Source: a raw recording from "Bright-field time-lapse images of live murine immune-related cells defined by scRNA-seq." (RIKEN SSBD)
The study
The depositors filmed single live mouse cells, then isolated each with an automated cell picker and assigned its type by single-cell RNA sequencing. One set covers three cell lines (T cell, leukemia, hematopoietic progenitor); the other covers primary blood CD4+ T, CD8+ T and B cells.

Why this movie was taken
It is one of many recordings linking a cell's appearance over time to its sequenced type, and was not chosen for any event. This cell was typed as the leukemia line; the lines were imaged as a mixture (inferred from the file name). No treatment or control is recorded; medium, temperature and substrate are unknown. Greyscale bright field, 20x, one focal plane, no fluorescent marker: brightness is optical contrast and depends on focus. 30 frames, 1 min apart, 0 to 29 min. The field is 32 x 32 µm, enlarged 4x to 0.08 µm per pixel, with fixed contrast and no frames dropped or averaged. The crop appears re-centred on the cell in each frame (inferred), so travel cannot be measured and surroundings may shift.

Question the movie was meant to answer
No specific question is recorded; what do the cell's outline, surface and internal texture look like over 29 minutes, and do they change?

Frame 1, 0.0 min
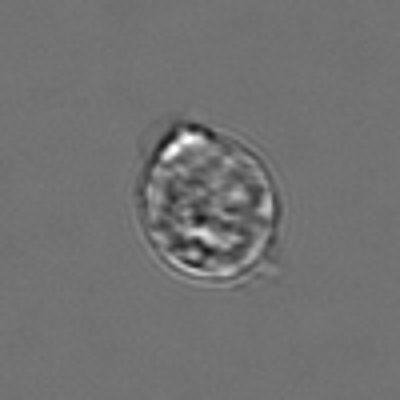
This is a single mouse leukemia cell, a blood-lineage cell that has lost normal control of its growth. Cells of this kind usually grow in suspension. A large nucleus fills much of the volume, and the thin surrounding cytoplasm holds mitochondria, vesicles and sometimes lipid droplets. Beneath the membrane, an actomyosin cortex keeps the cell round. Where the cortex weakens or detaches, internal pressure can push out a bleb, whereas local actin assembly can extend a ruffle or thin protrusion. The recording asks how much of this remodelling a cell later typed by sequencing shows in half an hour.

The cell now appears intact and probably alive: it is about 11 µm across, with a continuous, sharp boundary and a richly textured interior. It is not perfectly round. One end is drawn into a blunt corner with the strongest contrast on the cell, which could be a cortical protrusion, a thickened cytoplasmic cap or a contact point with the substrate. On the far side, a faint short spike leaves the surface, perhaps a filopodium or retraction fibre. Coarse granules cluster toward the end opposite the corner, probably organelles, but without a label the nuclear border cannot be placed. One frame cannot show whether this asymmetry is stable polarity or passing shape change.

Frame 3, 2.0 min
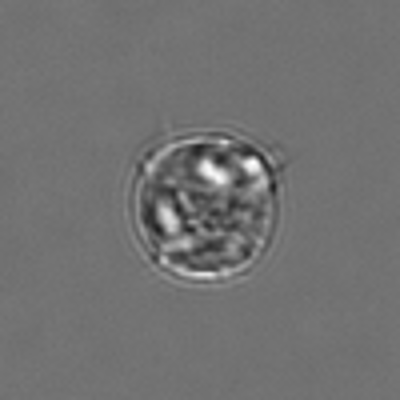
The cell reshapes its surface within a minute or two, so the initial corner was a passing shape rather than a stable front. At 1 min, the corner is sharper, a second contrasted corner has formed about 6-7 µm along the margin, and the face between them is flat and faintly edged, as if a thin sheet spanned them. A faint lobe also lies just beyond the site of the earlier spike. By 2 min, the outline is nearly circular, still about 11 µm across. Membrane folds or ruffles, built by local actin assembly and then drawn back by cortical tension, would fit the angular edges better than smooth, dome-shaped blebs. Speed alone cannot decide, because in other cells blebs swell in 10-30 s and are drawn back over 1-2 min [PMC4632591].

The cell could also have rolled, turning a protrusion to face the objective. Its internal pattern is thoroughly rearranged, with compact, high-contrast patches now lying inside the outline; these may be surface folds seen face-on, or organelles and vesicles brought into focus. Rolling and retraction could both contribute. Fine projections still leave the edge, so rounding has not made the surface entirely smooth, and the boundary remains continuous, with no sign of lysis.

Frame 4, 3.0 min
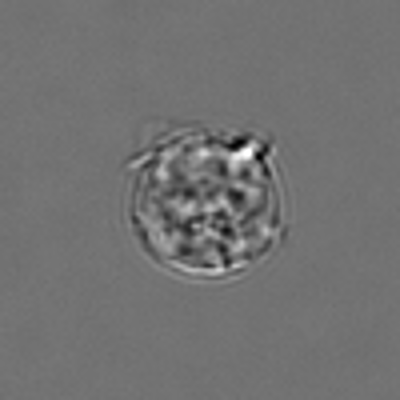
The cell is throwing out surface folds again, so the near-circular outline at 2 min was not lasting rounding. A thin, straight flap now leaves the margin almost tangentially and reaches roughly 2 µm beyond the body. On the same half of the cell, a compact, strongly refracting corner has formed at the rim. The flap is probably an actin-built ruffle seen edge-on, though a filopodium could look similar in one focal plane. Neither structure resembles a smooth, dome-shaped bleb.

The large, high-contrast patches that lay inside the outline have gone, leaving a finer, more even granular texture. This favours reading them as folds on the face of the cell rather than large organelles. They may have been withdrawn while new folds formed, or the cell may have rolled and carried them to its edge; a focus shift could also contribute. The main body remains about 11 µm across, so the remodelling appears confined largely to the surface, without obvious swelling or shrinkage.

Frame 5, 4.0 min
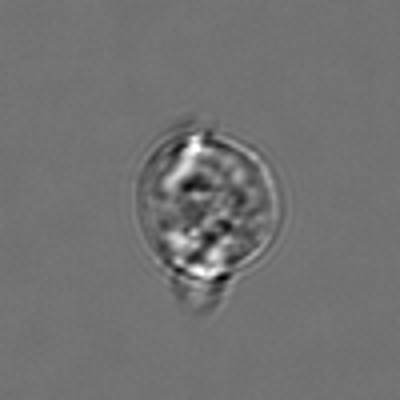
The cell has pushed out its largest protrusion so far: within a minute, a pale, broad lobe about 4-5 µm wide extends roughly 3 µm from a part of the margin that was smooth at 3 min. The lobe lacks the coarse granules of the body, so it is probably thin cytoplasm from which organelles are excluded. Its straight sides and faint, ill-defined tip fit an actin-driven sheet or ruffle better than a pressure-driven bleb, which would usually have a crisp, rounded edge. A bleb lying out of focus remains possible.

The earlier flap and corner are no longer in place. Near the opposite pole, a high-contrast ridge now runs from the rim about 4 µm inward across the cell. Its continuity with the margin supports the reading of such patches as surface folds. Rolling could have moved the old corner here, but the flanks are smooth and the body is still 11-12 µm across, so the activity is concentrated at two opposite sites. One frame does not establish a lasting front and rear.

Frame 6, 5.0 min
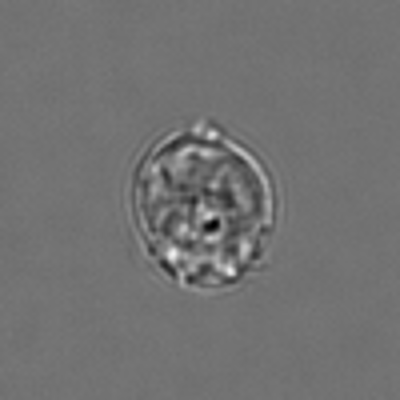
The cell has drawn in its large lobe as fast as it made it, so the lobe lasted no more than about two minutes. At that pole the margin is now a shallow, smooth cap about 4-5 µm wide, flanked by small notches. Its width matches the lobe's base, so it is probably what remains after actin disassembly and cortical tension pulled the sheet back. A lobe folded under the cell or tilted out of focus could look similar. The crisp, rounded cap also leaves a bleb-like contribution possible.

At the opposite pole, the long ridge has gone and only a small, knobbly projection about 1 µm high remains, consistent with a collapsing fold. Activity therefore persists at both ends, but the structures do not, and a fine spike has appeared on one flank that was smooth at 4 min. A compact, high-contrast spot about 1.5 µm across stands out inside, near a weaker one seen at 4 min; it could be a vesicle, lipid droplet or surface pit. The boundary remains continuous.

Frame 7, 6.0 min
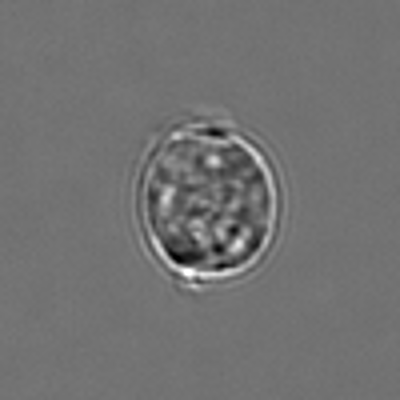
The cell finishes clearing the pole that carried the large lobe and starts reshaping the opposite one. At the former lobe site, the shallow cap and its notches have merged into a smooth curve, leaving only a bead under 1 µm near one old notch. This fits cortical tension completing the retraction, with the bead as a remnant fold. The fine spike on the flank is no longer visible.

At the other pole, a low, lens-shaped cap about 4-5 µm wide replaces the small knob, with faint material just beyond it. The knob may have spread into a new ruffle, or a fold may have turned edge-on; a shallow bleb is also possible.

The single compact spot has given way to two smaller ones nearby, so it is not a reliable landmark; rolling or organelle movement could explain this. The rim is now more evenly contrasted, so a focus change may contribute, and the slightly narrower outline, 10-11 µm, is not good evidence of shrinkage.

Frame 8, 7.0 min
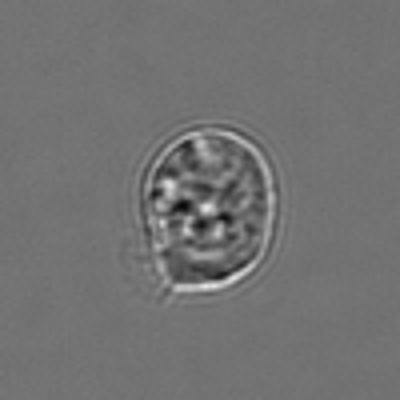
The cell switches its activity back to the pole that made the large lobe, while the opposite pole relaxes: the lens-shaped cap has gone within a minute, leaving a smooth curve. The active pole is now drawn into a sharp corner with a short spike, between a nearly straight end and a straightened flank. The cell is longer, about 13 by 10 µm, without clear widening. Clearing of this pole at 6 min was therefore only a pause, and the bead there may have marked a site ready to protrude again.

Just inside this end, a zone about 2 µm deep has few granules, bounded by a faint arc. It is probably a new cap of organelle-poor cytoplasm, pushed by actin or pressure. Along the flank, the crisp rim becomes beaded, with faint material outside, as expected of a thin ruffle tilted out of focus. Rolling could contribute, since the internal granules are rearranged too.

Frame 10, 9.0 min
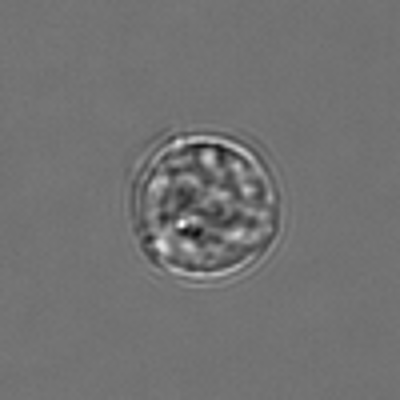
The cell makes and withdraws another protrusion within two minutes, now from a flank that was smooth at 7 min. By 8 min the earlier sharp corner is gone, although the flank beside it, ruffled at 7 min, still has a blurred rim and a faint, blunt corner. Elsewhere, a knob about 3-4 µm wide juts roughly 3 µm from the margin. Its ridged, tapered shape suggests a cluster of actin-built folds rather than a smooth bleb. A bright, patchy zone runs inward from its base, perhaps folds continuing over the cell's face or cytoplasm drawn toward it.

By 9 min the knob has gone and the cell is nearly circular, 11-12 µm across, as at 2 min. Cortical tension probably pulled it round, although a fold turned toward the objective could be the compact, high-contrast spot now inside. Rounding is incomplete: a small step in the rim persists from 8 min, and a notch marks the flank where the blunt corner was.

The apparent two-pole pattern now looks doubtful; either protrusion sites wander or the cell rolls.

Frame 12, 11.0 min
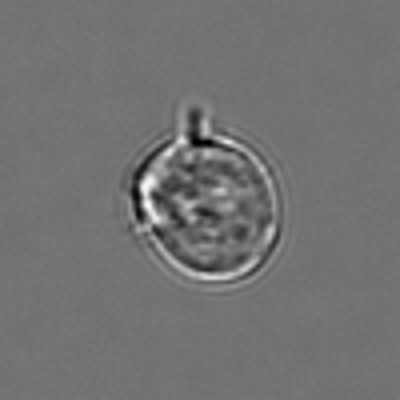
The cell leaves its near-round state at once and protrudes from several places. By 10 min the small step in the rim has become a sharp corner with a ridge behind it, and a thin, straight flap about 3 µm long leaves the margin near the old notch. By 11 min the flap has gone, while a blunt, straight-sided finger about 2-3 µm long stands close to where the corner was. Its shape fits an actin-supported projection, or a sheet seen edge-on, better than a round bleb.

The step, corner and finger are probably successive stages at one site, so activity can persist locally for about three minutes even as individual structures change. The neighbouring flank now carries a thick, strongly refracting crescent, perhaps a fold pressed against the rim.

The compact internal spot had vanished by 10 min as the edge projections appeared, again suggesting a surface fold, though rolling or focus could contribute. The body remains about 11-12 µm across with an unbroken boundary.

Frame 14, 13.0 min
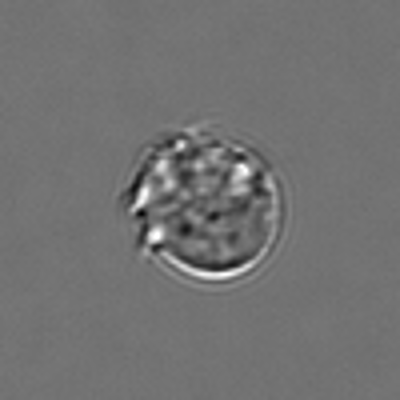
The cell replaces its single finger with many small folds, gathered along one side. By 12 min the finger has gone and its base is smooth. The neighbouring crescent has broken into several strongly refracting patches, supporting the reading that it was folded membrane. A faint projection, 1-2 µm long, leaves the far flank at 12 min but is gone by 13 min.

By 13 min the rough zone has widened to roughly half the margin, with sharp steps and small points, while the other half is a smooth arc. Actin is probably driving many short ruffles there, while cortical tension keeps the rest taut. The patches inside may be folds on the cell's face, but the compact spot seen at 12 min could be a vesicle.

This flank has stayed active for at least two minutes, outlasting its individual folds. That could be brief polarity, or rolling may have brought a ruffled face into view. The body remains 11-12 µm across, without the shrinkage or rounded blebs that would suggest apoptosis.

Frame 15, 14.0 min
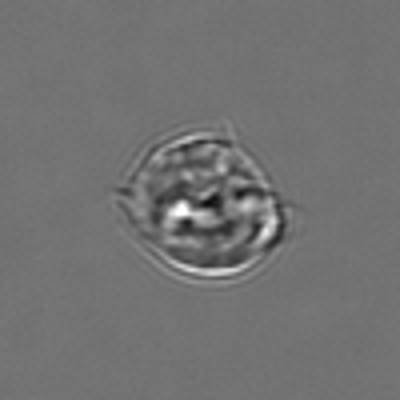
The cell smooths the flank that was ruffling and draws part of it into a tapered point, so that broad rough zone lasted only two to three minutes. The steps and patches there have given way to smooth edges that converge on a pale tip with a faint, open end. The outermost 2-3 µm holds few coarse granules, as at 7 min, which fits a thin, actin-supported sheet of organelle-poor cytoplasm; a sheet tilted out of focus could look the same.

The opposite flank, smooth at 13 min, now bears a sharp step and a thick, strongly refracting crescent, probably a fold pressed against the rim. A fine spike leaves a third site. A high-contrast ridge about 4 µm long has appeared over the middle of the cell. Rolling could have carried the former rim folds there, though new folding is equally possible.

The cell is now about 13-14 µm long, tip included, and 11 µm wide; the extra length is mostly the tip, so it is not evidence of growth.

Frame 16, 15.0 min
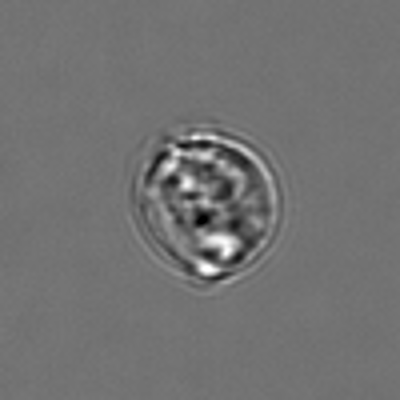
The cell pulls itself back toward a compact outline, about 11 by 12 µm, while keeping folded membrane at two nearly opposite sites. The tapered tip, the fine spike and the stepped crescent have all left their 14 min positions within a minute, consistent with sheets collapsing under cortical tension. One formerly smooth arc now comes to a blunt corner with a strongly refracting spot and a curved patch just inside it. Across the cell, the rim is notched between two short, thick ridges.

These sites are spaced roughly as the old crescent and tip were, so in-plane rotation by about 60° could have carried both around as the tip retracted. New folding is equally possible, because the ridge over the middle has broken into smaller patches.

Between the sites, a granule-poor strip 1-2 µm wide lies along one flank, probably a thin sheet or fold held close to the body. The boundary remains unbroken.

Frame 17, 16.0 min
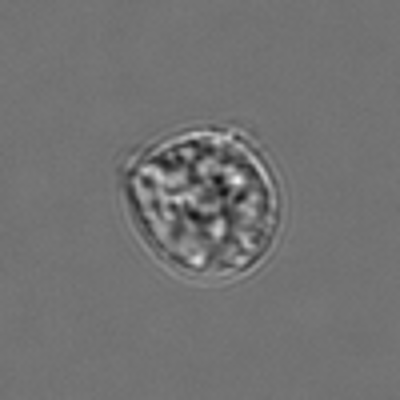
The cell flattens most of its thick folds within a minute, leaving a smoother surface with one sharp corner. The blunt corner, its strongly refracting spot and the curved patch behind it have gone, as have the two ridges around the notch. In their place, one flank meets a neighbouring arc at a pointed corner about 3-4 µm along the margin from the old notch, while a small step interrupts the formerly smooth far arc. The corner is probably a new ruffle or a remnant fold pulled tight by the cortex.

The spacing of these two sites no longer matches that at 15 min, so in-plane rotation alone cannot explain the change; refolding, or rolling out of plane, is needed.

The interior now shows finer, more even granules, as at 3 min, again favouring the large patches as surface folds, though a focus shift could contribute. At the old blunt corner, a faint, shallow cap remains, perhaps collapsing membrane. The body is still about 12 µm across, with no sign of swelling or lysis.

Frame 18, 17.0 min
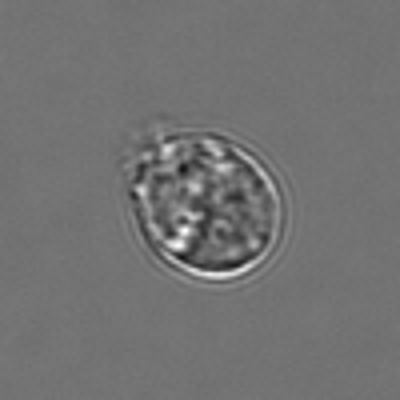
The cell concentrates its surface activity at the corner seen at 16 min, which frays into a ragged zone spanning about 5 µm of margin. Short knobs and notches replace the sharp edge there, and faint, wispy material reaches 1-2 µm beyond it. Actin is probably driving a cluster of small ruffles or fine projections, some out of focus. The rim cannot be traced cleanly through this zone, but leakage is unlikely because the body remains about 12 µm across and its contrast is preserved.

Elsewhere the cell becomes smooth: the small step has gone, and the faint cap at the far pole has given way to a crisp, rounded rim, consistent with cortical tension drawing membrane taut. This one-sided pattern resembles 13 min but is more confined. It may be brief polarity, though rolling could again have brought a ruffled face to the edge. The coarse patches have shifted too, with two strong ones now near one flank, so they remain poor landmarks.

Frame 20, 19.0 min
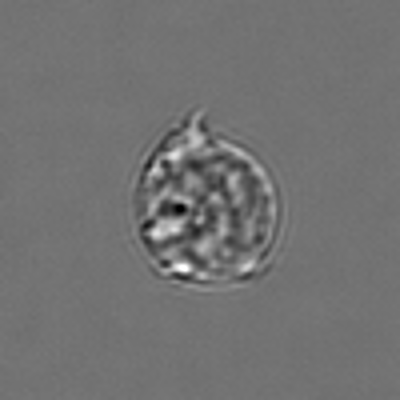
The cell clears the frayed corner, rounds up briefly, then sends out a single tapered projection. By 18 min the wispy material has gone and the outline is almost circular, about 11-12 µm across, with only a beaded rim left on that side. This quick recovery supports ruffling rather than leakage at 17 min.

By 19 min, a pale projection about 2 µm long rises from a margin that was smooth at 18 min, near the edge of the old ragged zone. Its broad, granule-free base narrows to a thin, bent tip, as expected of an actin-built ruffle seen edge-on or gathered into a point; a retracting sheet could look similar. The opposite end flattens between two strongly refracting corners, probably folds held against the rim.

A compact dark spot keeps nearly the same place from 18 to 19 min, while a large contrasted patch develops beside it. If this is one structure, perhaps a vesicle or a pit, it argues against much rolling in that minute and favours new folding.

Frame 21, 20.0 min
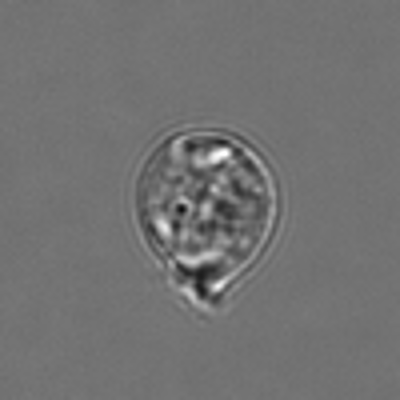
The cell swaps ends within a minute: it withdraws the thin bent projection and draws the opposite, flattened end into a thick taper about 3-4 µm long. The old projection site is now a smooth arc, with a strongly refracting patch just inside it that may be the collapsed sheet folded onto the cell's face.

The new taper grows from the end that lay between two folded corners at 19 min, so those folds were probably its precursors. A curved ridge about 3-4 µm long crosses its base, and beyond it the cytoplasm lacks the usual granules. Its notched, open-looking tip fits actin-built sheets converging better than a smooth bleb.

The compact dark spot, now clearly ringed, holds its off-centre place for a third frame. A half-turn in the plane would have moved it about 4 µm, so new protrusion is more likely than rotation. Its persistence favours a vesicle or droplet over a passing fold. The body remains about 11 µm wide.

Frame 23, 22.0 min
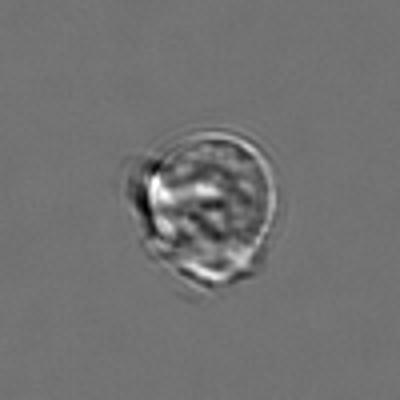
The cell keeps one pole active while its protrusion changes form, then adds a large fold on the neighbouring flank. By 21 min, the taper has narrowed to a ragged knob 3-4 µm wide with faint, splayed edges, as if its sheets were being gathered in. By 22 min, it has shortened to a low, faceted ridge, consistent with cortical tension drawing the membrane back. This pole has now been remodelling since its folded corners appeared at 19 min.

The flank was only beaded at 21 min. It now carries a strongly refracting crescent about 5-6 µm long, with material reaching 1-2 µm beyond it, probably a broad actin-built ruffle. The opposite half stays smooth, so the asymmetry may be brief polarity.

The compact dark spot lasted through 21 min, supporting a vesicle or droplet, but is no longer recognisable among new coarse ridges. Folds may hide it, or rolling or defocus may have removed it from view. The body remains about 10-12 µm across.

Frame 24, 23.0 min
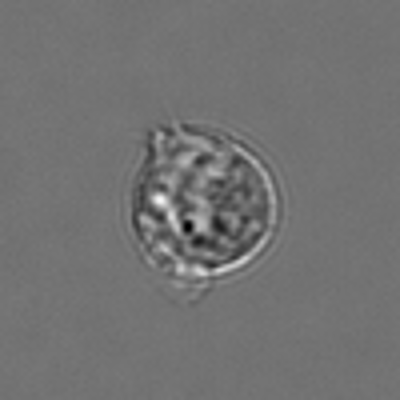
The cell collapses the large flank ruffle within a minute and moves its protrusions to either side of it. The thick crescent has given way to a smooth, rounded rim, and a bright streak about 3 µm long now lies 2 µm inside it. The ruffle probably folded back onto the cell's face, leaving the streak as its remnant, although rolling could also have turned it inward.

Beyond one end of that flank, the margin is drawn into a corner with two short prongs around a pale, open tip, resembling the actin-supported sheet at 14 min. Near the other end, the faceted ridge has gone, and a faint lobe 3-4 µm wide reaches about 2 µm beyond the rim, either a thin sheet or an out-of-focus bleb.

The far side stays smooth, so the one-sided activity outlasts its individual folds. A compact dark spot just under 1 µm across is visible again, but the intervening gap prevents matching it to the earlier vesicle candidate. The body remains 11-12 µm across.

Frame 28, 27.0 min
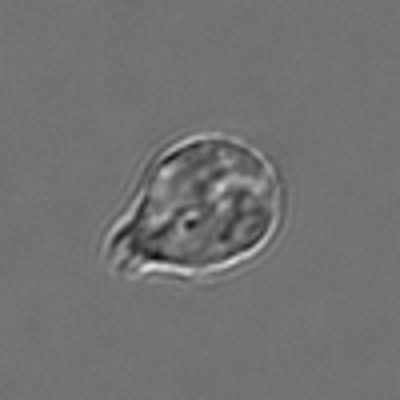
The cell clears its scattered folds, rounds up, then builds its most elongated shape so far around one protrusion. By 24 min the pronged corner and faint lobe have gone, replaced by a strongly refracting knob on the intervening flank and a thin spike elsewhere. By 25 min the cell is nearly circular, about 11 µm across, probably rounded by cortical tension, with thick patches held against one part of the rim.

A ridged finger about 3 µm long leaves that region at 26 min. By 27 min its base has broadened into a taper that draws the cell to roughly 15-16 by 11 µm. Its split, ridged tip fits actin-supported sheets better than a smooth bleb. The rest of the rim is smooth, suggesting brief polarity, but without measurable travel the taper cannot be called front or rear.

A compact dark spot holds nearly the same place from 23 to 27 min, probably a vesicle or droplet. This argues against substantial rolling and favours new protrusion.

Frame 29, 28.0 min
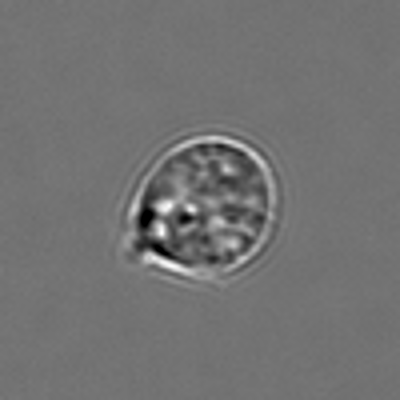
The cell draws its long taper back within a minute, returning from about 15-16 µm long to a rounded body roughly 12 µm across. Only a ragged, pale stub about 1 µm long remains at that pole, as expected if the actin sheets disassembled while cortical tension pulled the membrane in. Several strongly refracting patches have appeared just inside the stub, probably the withdrawn sheets bunched into folds, although organelles crowded into the pole or a focus shift could contribute.

Retraction is uneven: the flank beside the stub stays straight and thickly rimmed for about 5 µm, ending in a small, low corner, while the opposite margin is a smooth arc. This pole has therefore carried folds or protrusions since 25 min, again outlasting any one structure.

The compact dark spot has moved less than 1 µm, which supports a vesicle or droplet and favours retraction over rolling. The long internal streaks have given way to rounder granules, perhaps as stretched cytoplasm and surface folds relaxed.

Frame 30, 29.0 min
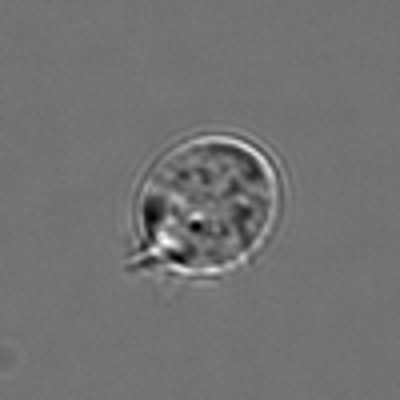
The cell protrudes again from the pole it had just retracted. Within a minute the ragged stub gives way to a thin, straight projection about 2-3 µm long. Its paired edges and slant to the margin fit an actin-built fold or sheet seen edge-on, though a narrow finger could look similar. A strongly refracting streak continues inward from its base, so the withdrawn folds at 28 min may have been gathered into this new one.

Cortical tension probably rounds the neighbouring flank: its straight, thick edge is now a beaded curve, and the low corner has gone. The body is about 11 µm across. The compact dark spot shifts only about 1 µm, favouring local remodelling over a large roll and still suggesting a vesicle or droplet.

This pole has been active since 25 min, and the rougher part of the margin has stayed on this side of the cell since 19 min, within a sector of about 80°, while individual structures came and went. A polarity lasting ten minutes, or a lasting contact, would explain that better than free rolling. Over 29 minutes the cell has repeatedly folded and smoothed its surface, without sustained swelling, lysis or division; whether this marks the leukemia type cannot be judged from one cell.

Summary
This leukemia cell stays whole while constantly remodelling its surface. Actin assembly probably pushes out thin folds, sheets and fingers, and cortical tension then pulls them back and rounds the body. Without labels, neither force is seen directly. Individual structures rarely last beyond one or two frames. A blunt corner at 0 min is lost by 2 min; a broad, granule-poor lobe appears at 4 min and is withdrawn by 5 min, and that pole is smooth apart from a small bead at 6 min. A ruffled flank at 12-13 min gives way to a tapered tip at 14 min. Opposite ends swap activity at 19-20 min, producing a thick taper. The cell is longest at 27 min, about 15-16 µm, shortens by 28 min, and sends out a straight projection from the same pole at 29 min. Between bursts it rounds up, most completely at 9, 18 and 25 min. The body stays about 10-12 µm across, without sustained swelling, lysis or division.

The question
The movie answers this partly. The outline alternates between nearly round (9, 15, 18, 25 min) and cornered, tapered or fingered (0, 4, 14, 20, 27, 29 min), so shape clearly changes within a minute. The surface alternates between smooth arcs and folds, often concentrated on one side (13, 17, 22 min). Internal texture shifts between coarse, strongly refracting patches (2, 4, 14-15, 22 min) and finer granules (3, 10, 21 min). The pattern at the cell's centre is on average no more like the previous minute's than like one eleven minutes away, whereas two T-line cells and one rounder leukemia cell from the same dataset keep theirs from minute to minute. The cause is harder to read, because surface folds, organelles, rolling and focus overlap in one plane. Minute spacing also misses how most protrusions form. One cell cannot show whether this behaviour distinguishes leukemia cells: of three others typed as the same line, two are strongly elongated with a narrow tail and a ruffling opposite end, and one is round and quiet.

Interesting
1. Protrusion sites outlast their protrusions. From 19 to 29 min the rougher part of the margin stays within a sector of about 80°, and one pole carried successive structures from 25 to 29 min, perhaps a polarity site or substrate contact. I am fairly confident of the persistence, but not of its cause. Faster three-dimensional imaging with an F-actin reporter, with and without Arp2/3 inhibition, would test this; the reporter matters because losing Arp2/3 can itself make T cells bleb [PMC7028084].

2. A compact dark spot persists at 18-21 min and again at 23-29 min, moving less than about 1 µm per minute while nearby patches change. It is probably a vesicle or lipid droplet, and its limited movement suggests little rolling in those intervals. I am fairly sure it persists within each run, but unsure it is the same structure across the gap, or what it is. Lipid-droplet and lysosome dyes with focal stacks would help.

3. Rounding returns repeatedly but with no demonstrable rhythm. The roundest frames, 9, 15, 18 and 25 min, are 3-7 min apart, and roundness shows no clear periodicity over 30 frames. Confidence that a cycle is absent is low, because the record is short and sampled once a minute. Automated outline tracking over hours in many cells, with a myosin reporter and myosin inhibition, could separate rhythm from chance.

